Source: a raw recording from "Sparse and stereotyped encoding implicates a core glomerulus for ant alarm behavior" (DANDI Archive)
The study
The authors image odour-evoked calcium signals in the antennal lobe, the first smell centre of the brain, of living clonal raider ants (Ooceraea biroi). They ask how alarm pheromones are represented across its glomeruli and how alike this is between individuals. Other recordings use other alarm pheromones, general odorants or paraffin oil as negative control.

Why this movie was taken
It is one recording of many, not chosen for what it shows, from the unilateral alarm pheromone experiment. A worker aged 92-99 days (ObirOrco-QF2, 15xQUAS-GCaMP6s, ie1-DsRed) receives 48% 4-methyl-3-heptanol from 2.3 to 7.3 s. GCaMP6s in olfactory sensory neuron axons brightens as calcium rises. Right antennal lobe; up is lateral, right is anterior, though the picture may be rotated or mirrored. Left panel: fluorescence, dim planes brightened. Right panel: rise over the first two volumes, black 0% or less to white +150%; falls are not shown. Two-photon, 40 volumes about 1.2 s apart, 0 to 47.18 s; 0.385 µm per pixel. Each frame is a maximum projection of 8 planes, 15 µm apart, 35-140 µm deep, so depth is lost. Sideways movement was corrected; depth drift or other tissue movement can cause speckle, patches or bright edges at right. Bleaching was not corrected.

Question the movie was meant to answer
Does calcium in the antennal lobe change around the odour, and if so where, when and for how long?

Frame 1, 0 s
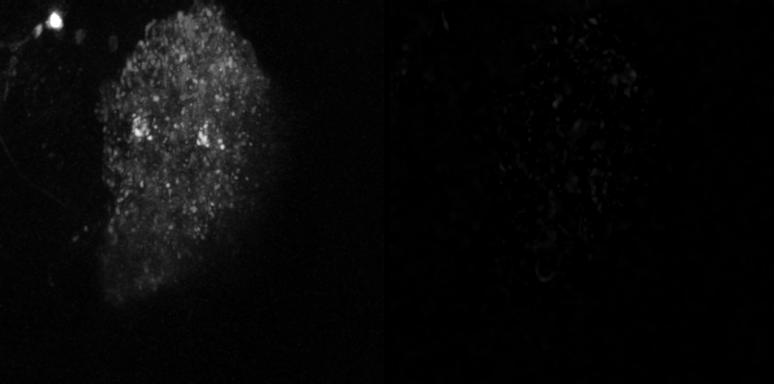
The antennal lobe is at rest, about 2 s before the alarm pheromone arrives. Its labelled parts are the axon endings of olfactory sensory neurons, whose cell bodies lie out in the antenna. Each neuron expresses Orco, the shared co-receptor, together with a tuning receptor that sets which odours open its channel. In insects generally, axons carrying the same receptor converge on one glomerulus, where they synapse onto projection neurons and local interneurons, neither of which is expected to carry the reporter here. Spikes reaching the endings open voltage-gated calcium channels, and GCaMP6s brightens as that calcium drives transmitter release. The experiment asks which of the ant's roughly 500 glomeruli 4-methyl-3-heptanol recruits, and for how long.

The axons fill a dense, speckled lobe, probably many varicosities holding resting GCaMP6s; individual glomeruli cannot be outlined because depths are superimposed. Two compact clusters in the central lobe are brighter, which could mean more reporter, denser endings or higher resting calcium. A very bright body with thin processes lies outside the neuropil, and its identity is unclear. The change map shows only faint scattered specks, as expected when this volume helps define the baseline, so no glomerulus is yet active above rest.

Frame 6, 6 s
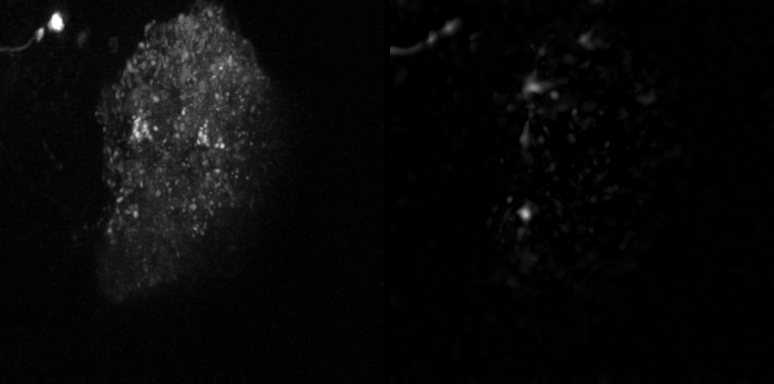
No glomerulus yet shows a rise that can be trusted as odour-evoked calcium, although the odour began nearly 4 s ago. Such a lag fits this preparation: in a later study using it, responses were typically detected only after the first five volumes (PMC11265976). A compact spot near the lobe's edge, medial to the two resting-bright clusters if the orientation holds, appears within one volume by 4 s and keeps its place through 6 s. It is about 4 µm across, the scale of one bright ending. In a second 4-methyl-3-heptanol trial of this ant a bright ending already sits there at rest and this early rise is absent, so an ending carried into a sampled plane is likelier than receptor-driven firing. A second focus, on the lateral side, begins as an arc at 2 s, fades at 4 s, then returns and sharpens, and could hold an early weak response.

The tissue probably also shifted in depth. From 2 s, almost at odour onset, a process joined to the bright body outside the neuropil comes into view, and widespread patches appear but mostly subside by 6 s. The ant may have moved its brain as the air stream switched or the odour arrived. The two clusters stay near resting brightness.

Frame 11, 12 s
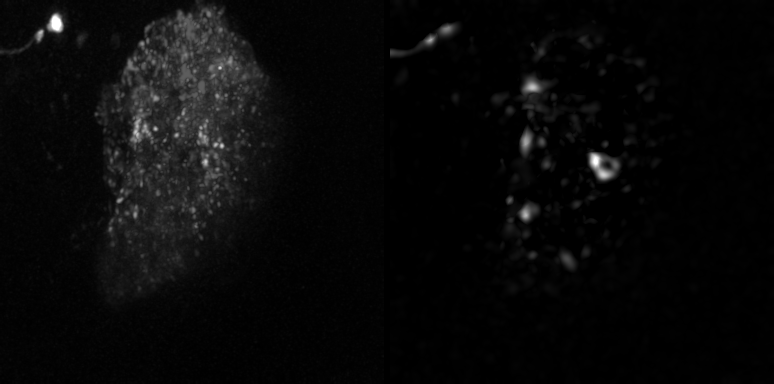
The axon endings of one glomerulus fill with calcium, and they do so mainly after the odour ends at 7.3 s. Scattered patches occupy its site at 7 to 8 s, sharpen into a ring by 10 s and hold through 12 s, the strongest rise in the lobe. The same ring forms at the same place and time in a second 4-methyl-3-heptanol trial of this ant, and 4-methyl-3-heptanone lights that site a few seconds earlier, so these neurons very probably carry a receptor for both compounds. Late peaks are usual in this preparation, where response strength is read from volumes 9 to 14 (PMC11265976); slow odour delivery could contribute. In honeybees, sensory axons lie mainly in a glomerulus's outer regions (PMC4148592), which could leave the centre dark.

A fainter patch near the lobe's medial end also rises from 10 s. It recurs in the second heptanol trial but not with heptanone, as expected of a second, alcohol-selective glomerulus.

Movement still contributes: the process outside the neuropil fades at 7 s and returns by 8 s, while the two resting-bright clusters change shape. The lateral focus and a spindle beside one cluster strengthen, then partly subside. The medial spot barely weakens nearly 5 s after odour offset, as a displaced ending would.

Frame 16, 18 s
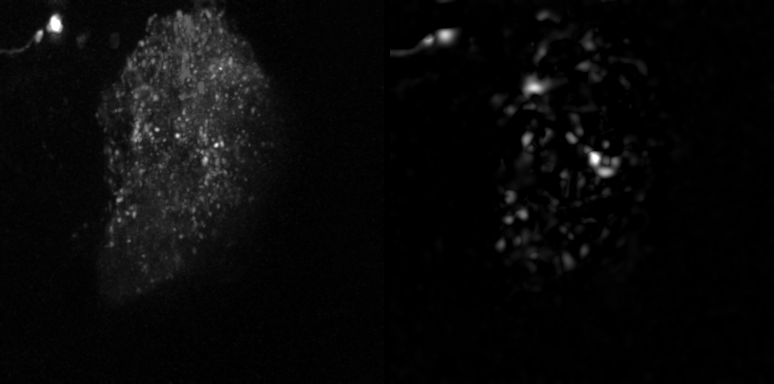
The ring glomerulus keeps its calcium raised about 11 s after odour offset, with no new compact region clearly joining it. Its rim is strongest around 14 to 15 s and only modestly weaker by 18 s, far longer than GCaMP6s alone should take to decay after firing stops. Its sensory neurons probably keep firing, perhaps on pheromone lingering at the antenna; calcium released from stores inside the endings could add to this, as proposed for 5 s odours in flies (PMC3226658). Its outline opens on one side from 16 s while the opposite rim stays bright. The second heptanol trial opens similarly, so this probably reflects which endings lie in the sampled planes, or uneven calcium decline. The fainter medial-end patch also persists, dipping at 17 s.

The lateral focus nearly vanishes at 17 s and returns within a single volume, so movement dominates its changes even if a response lies beneath. Specks spread across the lobe, without the compact footprint expected of newly recruited glomeruli. The medial spot splits into small specks by 16 s, as expected if a displaced ending is leaving its plane.

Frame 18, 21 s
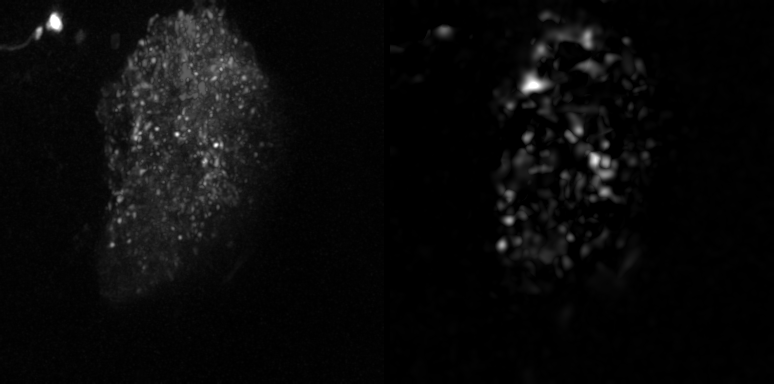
The lobe most likely moved in depth again, while the ring glomerulus still holds raised calcium in its endings. At 21 s, more than 13 s after the odour ended, the lateral focus strengthens within one volume while patches spread along the lobe's lateral end and through its interior. Between 18 and 21 s, the rise along the process outside the neuropil disappears and its bright body dims in the change map. A faint streak also appears just beyond the lobe's opposite, medial flank. Sensory axons of separate glomeruli could fire together, but that would not explain structures outside the lobe gaining and losing signal.

The ring's brightest rim changes little while the specks around it roughly double, so displacement does not account for the ring itself. Its middle brightens and a spot joins below in step with those specks, so these additions are probably other endings brought into the sampled planes. The fainter patch at the medial end weakens, which suits its calcium starting to clear.

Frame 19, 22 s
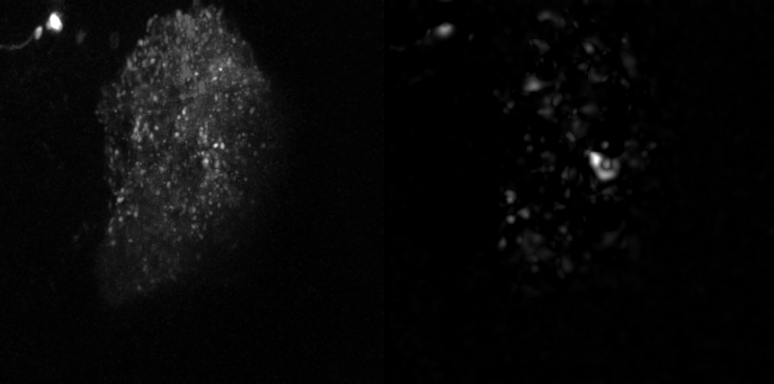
The lobe most likely settled back from the brief depth shift at 21 s, so no new firing is needed to explain this interval. Within one volume the patches at its lateral end and in its interior subside, the lateral focus dims and the streak beyond the medial flank disappears. Meanwhile the bright body outside the neuropil regains its rise, and the two resting-bright clusters recover some of their bright spots.

The ring keeps its strong, continuous rim, open on one side as before, although a spot remains in its middle. With the surrounding specks gone, it stands out as the one clear site of raised calcium nearly 15 s after odour offset. That independence from the movement around it is what a real, slow response in one glomerulus's axon endings should show. Prolonged firing of its sensory neurons is the likeliest source, though the movie cannot tell it from slow clearance of calcium inside the endings.

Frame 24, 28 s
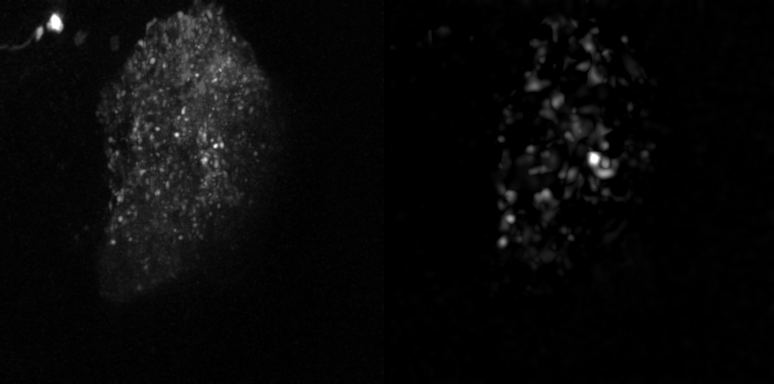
The lobe probably keeps rocking in depth, with no glomerulus clearly joining in, while the ring glomerulus's calcium remains high. The process outside the neuropil gains signal at 23 s, loses it by 24 to 25 s, regains it at 27 s and nearly loses it again at 28 s, while the lateral focus peaks at 25 s and then dims. The ring's rim weakens by less than a fifth at 24 to 25 s and recovers by 27 s, which suits raised endings moving partly out of and back into a sampled plane better than two bouts of firing. Yet at 28 s its rim and inner spot stay strong as the outside process fades, so the two are not locked together. The faint patch at the lobe's medial end has sunk close to baseline, so calcium there has probably cleared sooner than in the ring.

A two-lobed patch appears by 25 s near the older spots at the lobe's edge and loosens by 28 s, amid rises scattered across the lobe. Late calcium entry into one glomerulus's axons is possible, but one resting-bright cluster has lost its pattern, so displaced endings are likelier.

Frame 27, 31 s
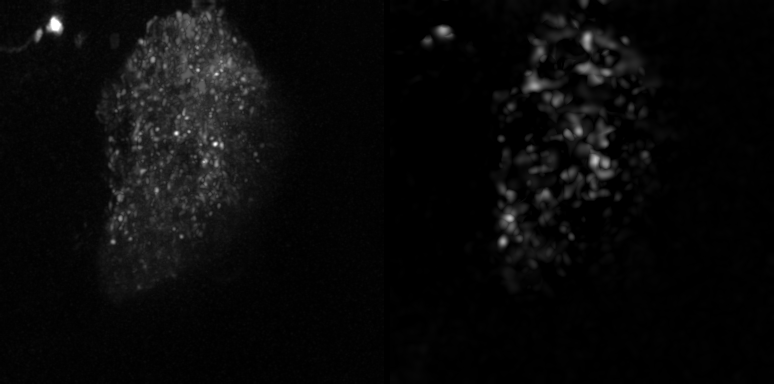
The ring glomerulus probably begins to clear its calcium, while the rest of the lobe is displaced in bouts. The ring's brightest rim falls step by step from 28 s and has lost about a quarter of its rise by 31 s, some 24 s after odour offset, as slow wind-down of firing would produce. Its inner spot instead fades by 30 s and returns at 31 s together with specks across the lobe, so that spot is probably displaced endings rather than part of the response.

Rises at the lobe's lateral end, including the lateral focus, strengthen at 29 s, subside at 30 s and spread again by 31 s. Such on-off swings between volumes are too quick for GCaMP6s, which should take longer to clear after real activity, and they involve much of the lobe rather than one glomerulus. The body outside the neuropil gains signal from 29 s, whereas it dimmed at 21 s, so it is a poor gauge of the lobe's depth. Small spots along the medial edge also brighten and fade with these swings, which fits displaced endings.

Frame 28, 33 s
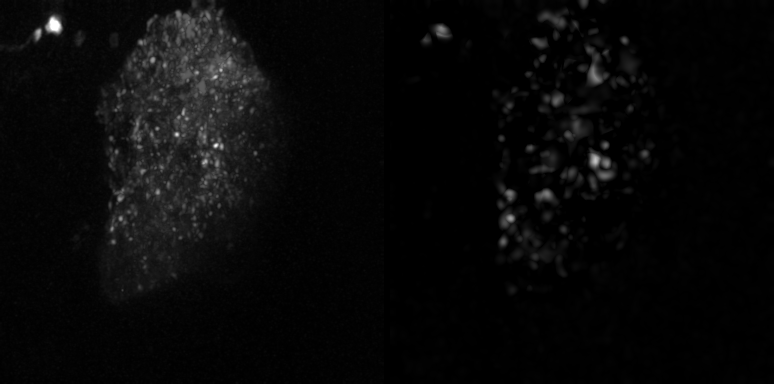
The lobe probably settles again after the displacement at 31 s, which leaves the ring glomerulus's slow decline easier to see. The broad rises at its lateral end and the branching patch just lateral to the ring collapse within about one volume, too fast and too widespread for GCaMP6s clearing after real firing. One compact, wedge-shaped rise remains at the lateral end, but it emerges from patches already there, so it is weak evidence of new calcium entry.

The ring keeps its place, inner spot and lower rim while its surroundings fade. Its brightest rim holds the lower level reached at 31 s and does not climb back as the lobe settles, so that loss probably reflects falling calcium more than displacement. About 25 s after the odour ended, its sensory endings still stand well above baseline. The two-lobed patch near the lobe's edge also remains, after fluctuating with the lobe's movement.

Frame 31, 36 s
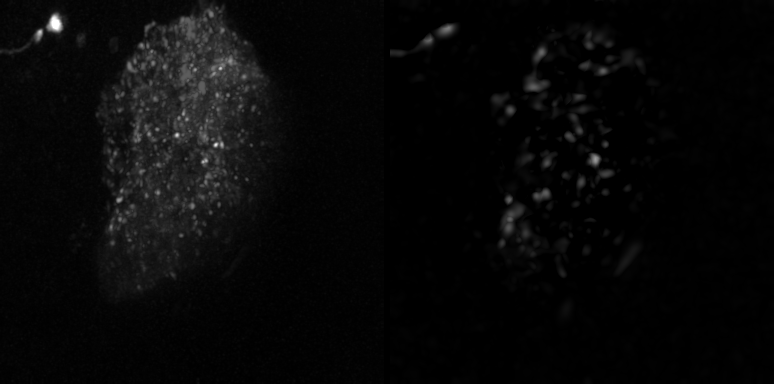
Calcium in the ring glomerulus probably keeps falling while the lobe shifts in depth again, and both change how it looks by 36 s. Rises flare through the lobe at 34 s, collapse at 35 s and partly return at 36 s, with the same patch near the lateral end's edge appearing, vanishing and reappearing. Outside the neuropil, the bright body loses its rise at 35 s, then regains it along with its process, while a streak beyond the medial flank emerges and persists, unlike its brief appearance at 21 s.

The ring's bright rim has dropped to about half its strongest level by 34 to 35 s and is lower still at 36 s, following the decline begun after 28 s. Its inner spot vanishes and its lower edge breaks up within one volume at 36 s, too fast for GCaMP6s, so endings shifting between planes explain that part. The two-lobed patch near the lobe's edge persists about 29 s after odour offset, with nothing to show that it is odour-evoked.

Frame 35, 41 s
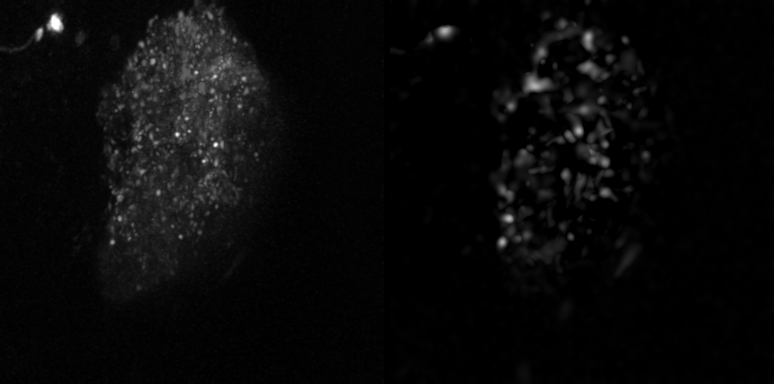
The ring glomerulus's response fades towards its end, while the lobe settles briefly at 38 s and then shifts to a different depth through 41 s. At 38 s rises fade across most of the lobe and the streak beyond the medial flank disappears, and the ring's curved lower edge reappears, joined to a bright rim fragment. The loss of that edge at 36 s was therefore displacement. The rim itself does not recover; it stays near two-fifths of its strongest rise, then sinks to about a quarter by 39 to 41 s, as calcium clearing from one glomerulus's endings would.

From 39 s the ring's outline breaks up while patches spread through the lobe; by 41 s the lateral focus is strong and the two-lobed patch has given way to compact spots along the edge. Widespread firing of sensory axons nearly 34 s after odour offset is conceivable. However, the process outside the neuropil loses its rise from 39 s, the streak reappears at 41 s, and speckles in the resting lobe rearrange, all favouring displaced endings.

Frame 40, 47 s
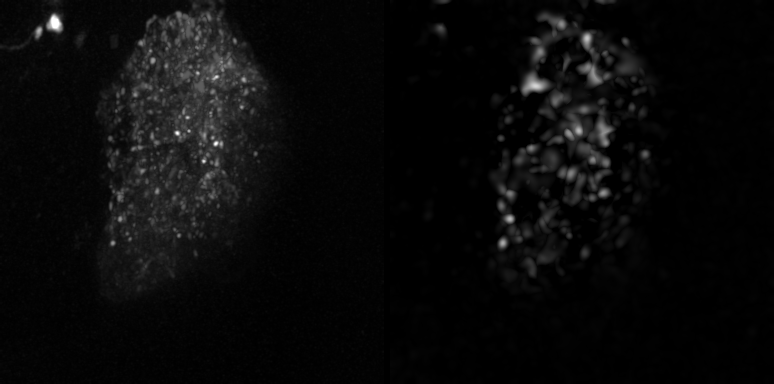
The ring glomerulus's response is essentially over, and the lobe has probably come to rest near a new depth, its sensory axon endings displaced from their baseline planes rather than freshly firing. A similar mosaic of rises is present from 42 s to the end. It dims together at 44 s and returns by 45 s, an on-off step too brief and widespread for real calcium clearing and re-entry. A similar late mosaic ends a second 4-methyl-3-heptanol trial of this ant, so the drift in depth repeats across trials. The streak beyond the medial flank fades after 42 s and is essentially gone by 47 s, and the outside body keeps only a weak rise, so depth still varies slightly.

The lateral focus is strong apart from the dip at 44 s and compact medial-edge spots persist, but no continuous ring re-forms; its old rim is lost among the mosaic at roughly a quarter of its peak. Nearly 40 s after the odour ended, the lobe has not returned to its starting pattern. The ring is the securest response to 4-methyl-3-heptanol here, and the fainter medial-end patch is a probable second one. The early medial spot and the mosaic are better explained by movement.

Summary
Olfactory sensory neurons carry odour information from the antenna to the antennal lobe, where in insects generally axons sharing a receptor converge on one glomerulus. Spikes let calcium into these endings, and GCaMP6s reports it as transmitter release is driven. At 0 s the lobe was at rest, with two bright clusters of endings. During 4-methyl-3-heptanol (2.3 to 7.3 s) the lobe shifted and a compact medial spot appeared, probably a displaced ending; no glomerulus clearly responded until about 7 s. After offset, one glomerulus rose as a ring by 10 s, was strongest around 14 to 15 s, fell to about half by 34 to 35 s and to a quarter by about 40 s. A fainter patch near the lobe's medial end rose from 10 s and was near baseline by 28 s. Rises also flickered across the lobe between single volumes, and a process outside the neuropil appeared and vanished, so the brain was moving in depth. From 42 s a new mosaic largely persisted, suggesting that the endings settled away from their starting depth.

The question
Yes, sparsely. The ring glomerulus is a probable odour response: it begins as the odour ends, outlasts it by about 30 s and rises and falls largely independently of the lobe-wide flicker. It recurs at the same place and time in a second 4-methyl-3-heptanol trial of this ant, the same site responds to 4-methyl-3-heptanone, and two other ants show a comparable late, compact response in a similar part of the lobe. The medial-end patch (10 to about 25 s) is a weaker second candidate; it recurs in the second heptanol trial but not with heptanone. The lateral focus rises in both heptanol trials and more strongly with heptanone, so it may hold a response, but here its changes follow the movement. The early medial spot and the late mosaic are better explained by displaced endings. No broad activation follows the odour. No paraffin-oil trial was compared, so delivery effects are not excluded.

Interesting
1. The ring responds to both the alcohol and the ketone, the medial-end patch only to the alcohol. This matches the tuning of two known glomeruli, "panic glomerulus, broad" and "panic glomerulus, alcohol", the latter not responding to 4-methyl-3-heptanone (PMC11265976). That identity is a guess. Matching both sites to landmarks at full depth sampling and testing more odours would check it.

2. The ring's calcium stays high for about 30 s after a 5 s odour. Lingering pheromone, prolonged firing or calcium released from stores inside the endings could sustain it. Recording spikes in the antenna while measuring odour concentration there, then blocking store release, would separate these.

3. Tissue displacement began almost at odour onset, also in the second heptanol trial but not in the heptanone trial. The pheromone or the switch of air stream might trigger muscle contractions that move the brain; the link to odour is a guess. Filming the body across odour and oil trials would test it. The two resting-bright clusters both lose about a quarter of their brightness by 18 s, and the more posterior one about half by 47 s, against roughly a tenth for the whole lobe. Their pattern also changes, so displacement is likeliest, though bleaching or a calcium fall is possible.

